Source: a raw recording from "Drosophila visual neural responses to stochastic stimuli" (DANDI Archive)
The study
The authors image neurons of the motion-detection circuit in the optic lobe of living fruit flies during visual stimulation. They alter ion channel expression in single cell types to ask how the timing of inputs to the direction-selective T4 and T5 cells sets speed tuning.

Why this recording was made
It is one of many in the collection, not chosen for what it shows. The fly is female, with a dominant-negative Shaker potassium channel in Mi1, a medulla neuron that excites T4. Mi1 neurons carry GCaMP6f, which brightens as calcium rises; two-photon excitation is at 930 nm. One grey panel shows fluorescence. The clip lasts 59.69 s (195 frames, each the average of 4 raw frames, about 0.31 s apart), taken from raw frames 8545-9324 of 11368. Times assume 13 Hz; the series header says 3 Hz, taken to be an error. Averaging hides faster changes. Stored frames appear already motion-corrected, so black margins and jumps can occur; bleaching is uncorrected. Contrast is fixed, orientation may be rotated or mirrored, and scale is not recorded. The stimulus during this clip is not stored; horizontal stripes or uniform flicker are probably stray stimulus light.

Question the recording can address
Does fluorescence in the labelled Mi1 neurons change over this minute, and if so where and when?

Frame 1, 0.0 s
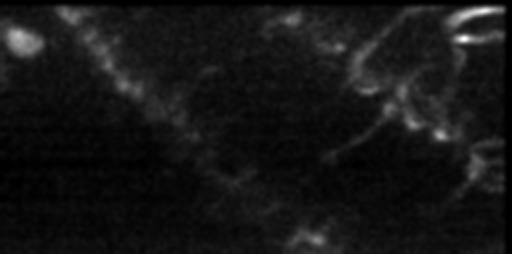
Mi1 neurons relay brightness increments through the medulla, one cell per column, each column viewing one point in space. From other work, L1 lowers its glutamate release when light rises, relieving Mi1 of inhibition; neurons downstream of L1 keep ON responses when they alone lose the glutamate receptor GluClα, so other inhibition, including GABA-gated, also contributes (PMC6845231). Mi1 depolarises, calcium enters, and its terminals in layers M9-M10 release acetylcholine onto T4 dendrites. T4 compares this input with differently timed ones from neighbouring columns, so Mi1's kinetics matter. Shaker normally carries a fast, inactivating potassium current that shapes depolarisation; its dominant-negative form should weaken that current in Mi1. GCaMP6f reports the resulting calcium, not voltage.

The labelled arbors appear to form two roughly parallel layers. A beaded band of neighbouring columns is probably the deep terminal layer, while a row of brighter varicosities across the neuropil may be the distal arbors. From one of these a thin, probably axonal process runs toward the band. Beyond them, curved outlines may be cell bodies with dark nuclei, or tracheae; the compact body beside the band remains unidentified.

The varicosities are brighter than the thin process, but arbor volume, expression and focus could explain that as well as calcium. One frame therefore sets a spatial baseline and cannot show whether any Mi1 is active.

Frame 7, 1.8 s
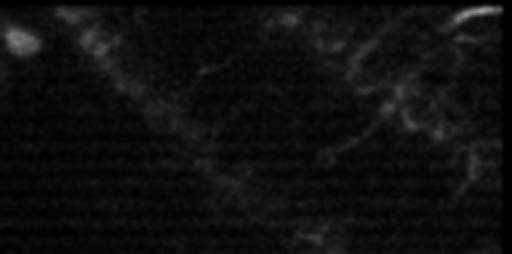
The Mi1 arbors lose about 40% of their GCaMP6f signal within the first 0.3 s, reach roughly half by 0.6-0.9 s, then stay low with only small fluctuations. If this is calcium, Mi1 depolarisation had ended and calcium was being pumped out and buffered; GCaMP6f can decay over a few hundred milliseconds. The deep band dims too. Evenly spaced stripes of probable stimulus light appear with the drop, so a visual transition may have ended the excitation, although one coincidence cannot establish that.

The loss differs between structures: about 80% in the lower of the two bright edges, about 60% in the upper one, half in the looping neurite, but only about a third, more slowly, in the compact body. A focal shift could cause this, but so could different Mi1 cells holding different amounts of calcium. The second thin process between the layers also loses signal, so no new neurite has come into view. The first frame may be an active moment rather than a resting baseline. After the drop, no column shows a sustained rise or an orderly sequence of activation.

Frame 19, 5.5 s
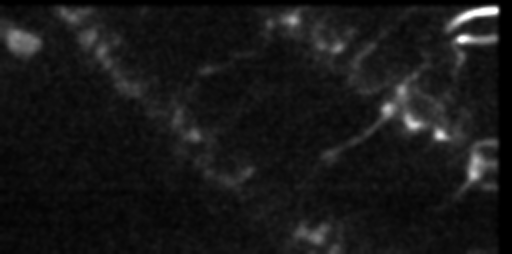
The Mi1 arbors regain GCaMP6f signal column by column, then together. The hook-shaped terminal at the deep band's lower end flashes first, at 2.5 s, about 2.5-fold and largely gone by 3.1 s. The ring of varicosities at the head of the thin process peaks at 3.1-3.4 s and partly fades, while a varicosity farther along strengthens at 4.6 s. Most then jump between 5.2 and 5.5 s; the ring roughly doubles in one step. In the deep band the main bead gains most, while the compact body barely changes.

Calcium entering different columns at different times would produce this staggering. The farther varicosity rises with the lower bright edge and with the fibre between them, as parts of one Mi1 would, so that edge is probably a cell body and its brightening does not argue for movement. The final jump comes exactly as the striped stray light ends and a brighter, fluctuating background begins, which fits drive to an ON cell. Focus may still contribute, but a visually driven rise is plausible.

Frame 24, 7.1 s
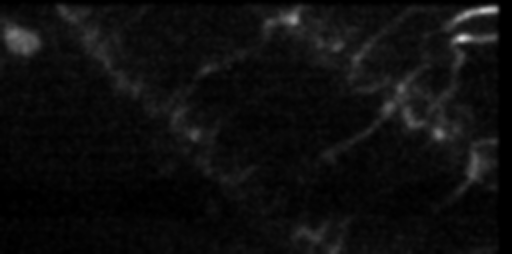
The Mi1 arbors lose GCaMP6f signal again, unevenly. The ring of varicosities at the head of the first thin process stays bright to about 6.5 s, then falls by half or more by 7.1 s. The farther varicosity dips at 6.2-6.5 s, partly recovers at 6.8 s and is dim by 7.1 s. The deep band loses its beaded contrast, while the compact body hardly changes.

The last step of the fall coincides with a clear drop in the fluctuating stray light, so reduced drive to these ON cells followed by calcium clearance is plausible.

A fibre from the lower bright edge to the farther varicosity is now easy to trace. It needs no change of focus, because edge, fibre and varicosity stayed bright longer than the ring, as one still-active Mi1 would. That fibre, and another leaving the lower outline, suggest Mi1 cell bodies with primary neurites and dark, GCaMP-poor nuclei. The second process between the layers also keeps its signal, with the upper distal arbor it joins. Small movements remain possible, but differing activity between cells explains the pattern more simply.

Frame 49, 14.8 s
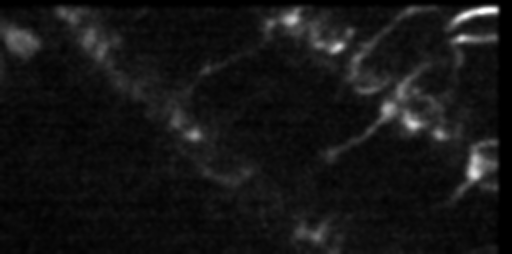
The Mi1 arbors dip, surge, collapse and recover in this interval. They reach a low at 8.3-8.9 s, when the stray light has also fallen, then surge by 10.2 s as it rises again. The surge is strongest in the farther varicosity and the lower bright edge, which brighten about three- to four-fold with the fibre joining them. When steady stripes return at 10.5 s the ring halves at once and reaches a second low near 11 s. This repeats the pairing seen at the start, so steady light may sustain less Mi1 calcium than fluctuating light does.

Recovery then runs at different speeds while the stripes continue: the ring and upper bright edge by 12.3-12.9 s, the upper distal arbor and the band's main bead by 12.9-13.5 s, the lower cell-body-like outline and its fibre only between 13.5 and 14.8 s. Such differences are expected if Mi1 cells are separately active. The compact body stays nearly steady throughout, arguing against a global loss of excitation or detection. The arbors look smeared at 8.9 s, so brief movement probably lowers that view. A rise in a soma is unusual evidence of calcium in flies, but here its own neurite rises with it.

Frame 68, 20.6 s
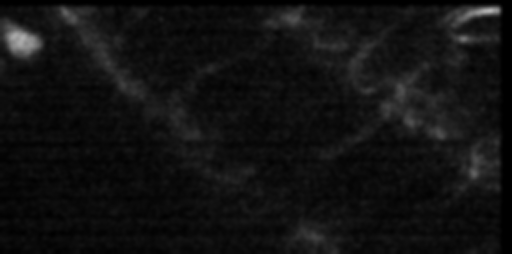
The Mi1 arbors enter a phase of large, brief GCaMP6f fluctuations as the stripes end near 15.4 s and the stray light begins to fluctuate. The ring peaks at 15.4 and 16.3 s and dips at 16.9 and 17.8 s, about one frame after the light falls. This is what ON cells following brightness with a short delay should do. The hook flashes repeatedly, near 16.0, 17.2 and 18.2 s, and a distal arbor connected to it by a faint arching neurite flashes at the same times, so they are probably one Mi1's terminal and input arbor.

The compact body brightens by 16.3 s to about twice its former level and stays high through the arbor dips, together with the neighbouring middle band. Its outlined area hardly changes, so movement into focus explains this poorly; sustained calcium in another labelled structure is more likely. It is therefore not a passive reference.

By 20.6 s nearly all arbors dim sharply, the band smooths and the lower cell-body-like outline almost vanishes, just as steady stripes return. A loss of visual drive fits this third coincidence, although diffuse varicosities leave room for some movement as well.

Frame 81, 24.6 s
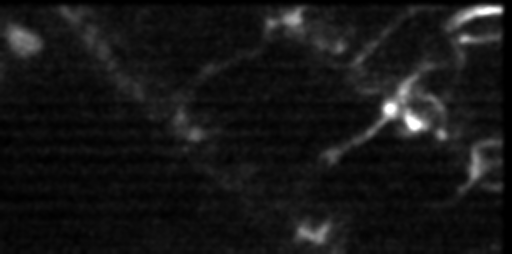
The Mi1 arbors stay dim until 21.8 s, apart from which GCaMP6f signal returns in steps, strongest in the ring-like distal arbor at the head of the first thin process. After a small rise at 22.5 s its varicosities double by 23.4 s, hold at 24.0 s, and double again by 24.6 s. The process and adjoining fibre rise with them, and so does a compact arbor lying beyond the hook, toward which the process points. Input arbor, axon and terminal of one Mi1 would share such a calcium rise.

The second process links the upper distal arbor to beads at the deep band, probably another Mi1. Both ends brighten by 23.4 s; the main bead dips at 23.7 s but is bright again at 24.0 s, and both remain high at 24.6 s.

Meanwhile the compact body dims and the hook falls to its lowest level, so cells differ in activity rather than all moving through focus together. The striped stray light stays steady throughout this recovery. Whatever drives it is therefore not a change in overall brightness; a local pattern, rebound or spontaneous activity could be responsible.

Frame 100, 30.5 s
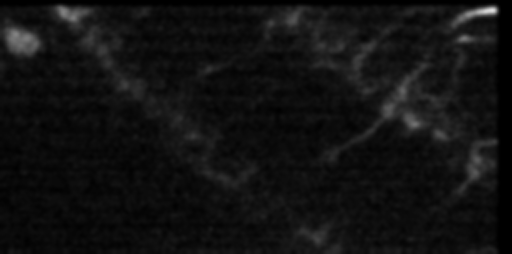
The Mi1 arbors keep a high but fluctuating GCaMP6f signal for about five seconds, then lose it. The ring falls to about 60% of its 24.6 s peak by 25.5 s, rebounds almost fully by 26.2 s, drops again by 26.8 s, holds a plateau to about 29.2 s, dips at 29.8 s, flashes at 30.2 s and reaches a low at 30.5 s. This is a string of brief events rather than one slow decline, and each is within GCaMP6f's own speed.

Different cells keep different schedules. The hook and its distal arbor flash at 25.8-26.2 s, the farther varicosity and the cell-body-like outlines join at 26.2-26.5 s, and the band's upper end is strongest at 29.2-30.2 s. By 30.5 s hook and main bead are both low. The compact body holds nearly steady.

The stripes end at about 25.2 s and return at about 30.5 s, bracketing this active phase, and their return again accompanies a sharp loss, of about half in the ring. Steady versus fluctuating light therefore does relate to Mi1 signal, although the ring's rise before 25 s came while the light was still steady, so it is not the only influence.

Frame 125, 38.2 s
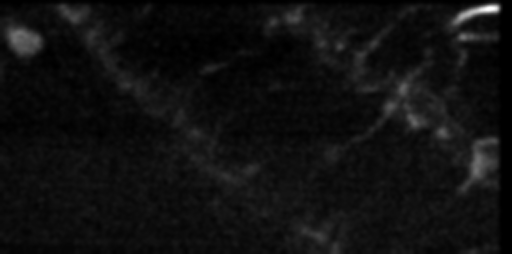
The Mi1 arbors stay at their lowest for the first 2-3 s of the new striped period, with one brief flash at 33.5 s in the farther varicosity, upper distal arbor and main bead. The upper deep band is most beaded at 31.7-33.5 s, and the upper bright edge recovers by 34.5 s, each independently of the ring.

As the stripes give way to fluctuating light near 35 s, the ring-like arbor more than doubles in one step and peaks at 35.7 s. It then drops by more than half at 36.3 s, just after the light falls, recovers, peaks again at 37.5 s and is low by 38.2 s. Its varicosities keep their arrangement, as calcium entering and being cleared would predict.

The hook follows its own schedule, peaking at 36.0 and 36.6 s. The distal arbor at the other end of the faint arching neurite flashes at the same moments, and the neurite itself is clearest then. It is probably another Mi1 whose axon becomes visible when its calcium is high, so its appearance is not evidence for a focal shift. The compact body stays nearly steady. Repeated responses to light are now a better account than repeated movement, though movement cannot be excluded in single frames.

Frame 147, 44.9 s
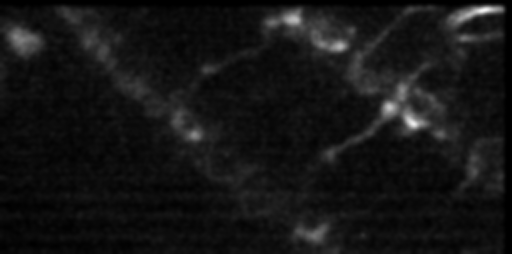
The Mi1 arbors pass through three brightenings, each involving different cells. At 39.4 s the varicosity beyond the ring, the lower bright edge and the fibre between them brighten strongly, with the lower cell-body-like outline, while the ring gains modestly. All are dim by 40.3-40.6 s as steady stripes return, the fourth such coincidence. Soma, neurite and arbor of one Mi1 rising together argue for calcium rather than for a focal change.

At 40.9-41.5 s the upper deep band strengthens, and by 41.5 s so does the main bead. The upper distal arbor, linked to that bead by the second process, doubles at the same time, as shared excitation of one cell should produce.

The view at 43.7 s is diffuse, probably from brief movement. From 44.0 to 44.9 s the ring, first process and the compact arbor beyond the hook climb together, with the main bead and upper distal arbors also bright. The farther varicosity, its edge and the hook stay low. Several columns are therefore active while others are not. The stripes are unchanged through this rise, so overall brightness does not drive it, although a local visual pattern could.

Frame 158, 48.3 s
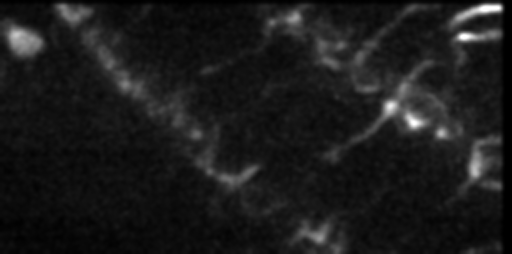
The Mi1 arbors fluctuate strongly in GCaMP6f signal, with timing that fits responses to light. The ring-like distal arbor peaks at 45.5 s, falls through 45.8 s to a low at 46.2 s, partly recovers at 46.8 s, is low again at 47.7 s and bright at 48.3 s. The striped light has ended and the background fluctuates: it is high at 45.5 s, very low at 45.8 s, low again at 46.8 and 47.4 s, and high by 48.3 s, and the ring follows these changes within about one frame. The varicosities keep their arrangement.

From 46.2 s the hook and the middle deep band rise and fall with the ring, the hook together with its own distal arbor, so common visual drive to several columns is likely. At the first fall, between 45.5 and 46.2 s, the hook, upper distal arbor and main bead decline with the ring, and the last two partly recover by 48.3 s.

The cell-body-like outlines follow too, as labelled parts of the same cells would. The compact body rises from 46.5 s to nearly twice its former level, so it joins this phase rather than serving as a control. Movement may add to single frames, but it would not be expected to track brightness.

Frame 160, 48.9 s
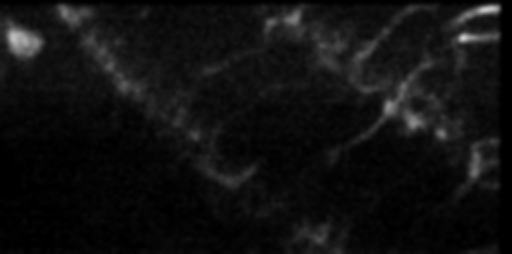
The Mi1 arbors lose GCaMP6f signal abruptly, mostly between 48.6 and 48.9 s, ending the brightening seen at 48.3 s. The ring-like distal arbor barely changes at first, then drops by nearly half without rearranging; the fibre and first process joined to it lose about 40%, only slightly less. The hook climbs a little further to 48.6 s and then loses almost two-thirds, with its own distal arbor losing about half. The lower deep band and the compact arbor beyond the hook dim too.

Diffuse stray light falls in two steps over the same 0.6 s, to one of its lowest levels. A light decrement withdraws drive from these ON cells, and from other work Mi1 calcium falls below rest during such decrements (PMC6079023). The background has been subtracted in this comparison, so less stray light does not itself explain the dimming.

The looping neurite and the compact body lose little, so detection has not failed everywhere. The lower cell-body-like outline loses almost half, as the arbors do. Movement cannot be excluded for one step, but a calcium decline following reduced light is the simplest reading.

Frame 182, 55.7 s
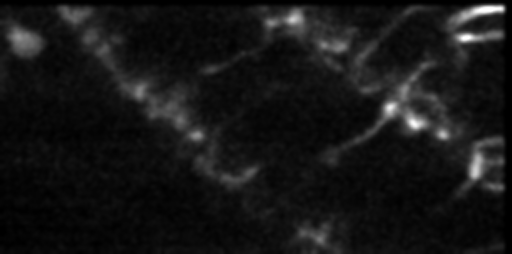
The Mi1 arbors brighten briefly at 49.5 and 50.2 s, then sink as steady stripes return at 50.5 s, reaching a low near 51.7 s. This is the fifth return of steady light to accompany such a fall. The ring then makes one clear transient, tripling by 52.6 s and fading by 53.5 s, before a lesser level to 54.8 s. The upper distal arbor and the band's main bead join at 52.6 s and are bright again near 54.5 s, as two ends of one Mi1 would be, while the hook stays low.

From 55.1 s nearly all arbors climb over three to four frames to a peak at 55.7 s, when the stripes give way to fluctuating light. The ring, hook, middle band, compact arbor beyond the hook and lower cell-body-like outline all take part, and the varicosities keep their places. Renewed calcium entry at input and terminal arbors is the likely cause.

The compact body stays high through the first arbor dip, then declines to 53.5 s and does not recover with the arbors, so it follows a course of its own. Focus could contribute to individual changes, but their repeated timing with the light favours visual drive.

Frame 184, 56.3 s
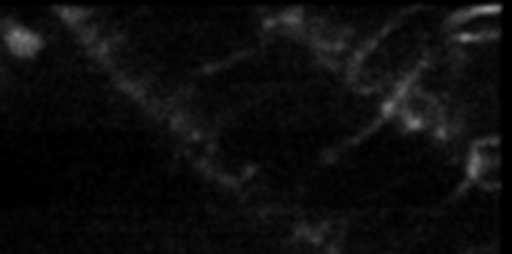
The Mi1 arbors lose the GCaMP6f signal gained at 55.7 s, in two steps that reach different cells in a different order. By 56.0 s the deep band and hook have lost over 40% while the ring-like distal arbor fades by only about 15%; by 56.3 s the ring has lost a further half, without rearranging, and the fibre and first process fall as much. The hook's distal arbor fades less than the hook in the first step. The structures belong to different Mi1 cells, so the lag compares columns, not the input and output of one cell.

The stray light stays moderate at 56.0 s and drops to one of its lowest values at 56.3 s, with the larger, shared fall. Reduced drive to ON cells, followed by calcium clearance, therefore fits the second step.

The 56.3 s view is also among the least sharp, and the blank margin is wider, so brief movement may exaggerate the loss. Across the preceding frames, however, margin width bears no relation to arbor brightness. The compact body dims only slightly, so detection has not failed everywhere. A calcium decline, perhaps exaggerated by movement, is the best reading.

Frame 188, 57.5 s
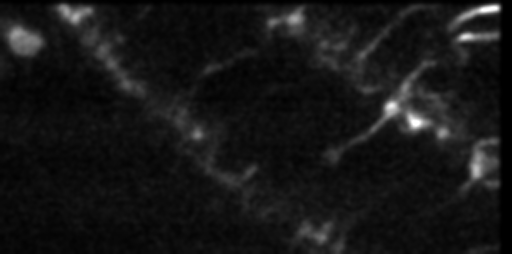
The Mi1 arbors regain GCaMP6f signal in two steps, with one column leading. The hook at the deep band's end more than doubles by 56.6 s while the ring-like distal arbor is still dim. The hook's own distal arbor, at the far end of the arching neurite, rises in the same frame, so this whole Mi1 leads rather than terminals leading input arbors. The ring jumps by 56.9 s, holds at 57.2 s and jumps again by 57.5 s, when the compact arbor beyond the hook, the main bead and the upper distal arbor also strengthen. The stray light recovers from its low over the same frames, so renewed visual drive reaching columns at different times is plausible.

The hook also led the preceding fall. Tissue retracing its path through focus should reverse that order, so this favours differences in calcium between cells. The hook dips at 57.2 s but is partly back at 57.5 s, so it does not simply trade places with the ring.

The first process and cell-body-like outlines strengthen with the ring, as labelled parts of active cells should, while the compact body rises only a little. Movement may contribute, but the sequence fits column-specific responses better.

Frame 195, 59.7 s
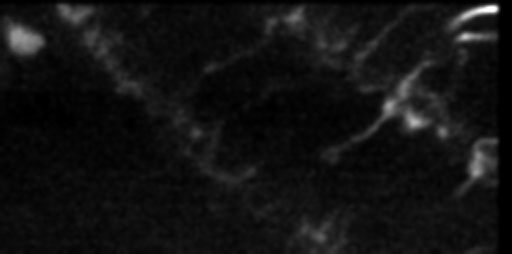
The Mi1 arbors hold a raised GCaMP6f signal for about two seconds, then lose it in an order that differs between columns. The upper distal arbor and the deep band's main bead brighten together at 58.2 s, with the second process clear between them; the bead fades by 59.1 s and the distal arbor largely by 59.4 s. Because they are joined by this process and have brightened together before, they are probably one Mi1's input arbor and terminal.

The ring-like arbor dips at 57.8 s but stays bright through 59.4 s, with the compact arbor beyond the hook, probably its terminal. The stray light is high to 58.8 s and drops at 59.1 s; the bead and hook are low at once, whereas the ring falls by almost a third only at 59.7 s. Its fibre and first process fade less, as expected if calcium clears fastest at synaptic sites. The hook is slightly brighter again as the ring fades, and the compact body stays raised.

Mi1 fluorescence changes repeatedly over this minute, in groups of structures that match single cells and with timing that matches the stray light. That makes visually driven calcium the likely main cause, with movement adding to some frames.

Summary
Mi1 carries brightness increments from the outer medulla to T4. From other work, light lowers glutamate release from L1, which helps to disinhibit Mi1 alongside other inhibition (PMC6845231), and calcium entry at its terminals drives acetylcholine release. Weakened Shaker current should alter how Mi1 depolarises, but GCaMP6f reports only the resulting calcium, and one fly cannot show the effect of the manipulation.

The stray light alternates about every 5 s between a steady, finely striped state and a fluctuating one with the same mean. Mi1 signal follows this rhythm. At each of the five returns of steady light, near 10.5, 20.6, 30.5, 40.3 and 50.5 s, the ring-like distal arbor falls to a low within about 1-2 s. It often begins to recover before the stripes end, as at 24.6 and 44.9 s, and averages about half as much signal again during fluctuating light, when peaks and dips follow one another within a second.

Structures that rise and fall together match single cells: the ring, its process and a compact terminal; the upper distal arbor and the band's main bead; the hook, its arching neurite and a distal arbor; and the farther varicosity, its fibre and a cell-body-like edge. Neurites mostly come and go with their cell's activity. Some views, such as 8.9, 43.7 and 56.3 s, also look smeared by movement. No orderly sequence across columns appeared.

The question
Yes. Fluorescence in the labelled neurons changes repeatedly, in distal arbors, deep terminals and cell-body-like outlines. The ring is low near 11, 21, 31-33, 40.6 and 51.7 s and high near 24.6, 26.2, 35.7, 45.5, 48.3, 55.7 and 57.5-59.4 s. The hook flashes mainly near 16-20, 26, 35-37 and 48-49 s, and the farther varicosity near 5.5, 10.2, 26.2 and 39.4 s.

Much of this is probably calcium driven by light. During fluctuating periods the arbor signal, after background subtraction, follows stray light one frame (about 0.3 s) later, with a correlation near 0.6 for the ring, above every time-shifted comparison; an unlabelled patch shows none. Focal movement would not be expected to do this. The stimulus itself is not stored, the delay is blurred by averaging, and the rises during steady light are unexplained, so no single event can be assigned to a stimulus. A control fly in the collection shows a similar 10 s Mi1 rhythm; a second recording from this fly shows the 5 s light alternation but only a weak arbor correlation with it.

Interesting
First, steady light sustains less Mi1 calcium than fluctuating light of equal mean. ON rectification could cause this, because increments raise calcium more than decrements lower it, or Mi1 may adapt to constant light. Confidence is high for the association, moderate for the cause. Repeating both states at several contrasts, with a calcium-insensitive red marker, would test it.

Second, the hook's column led the ring's at 56.6 s, and its distal arbor rose in the same frame as the hook. Whole cells, not terminals alone, therefore differ in timing, probably because each views a different point. Confidence is moderate. Mapping each column's receptive field with local flashes would test it.

Third, the compact body shares slow rises with the neighbouring middle band, at 16-20, 48-50 and 58-59 s, while following the ring only weakly. Its size barely changes, so movement explains this poorly. It could be a soma, a large neurite or another labelled cell. A volume stack or single-cell labelling would identify it.

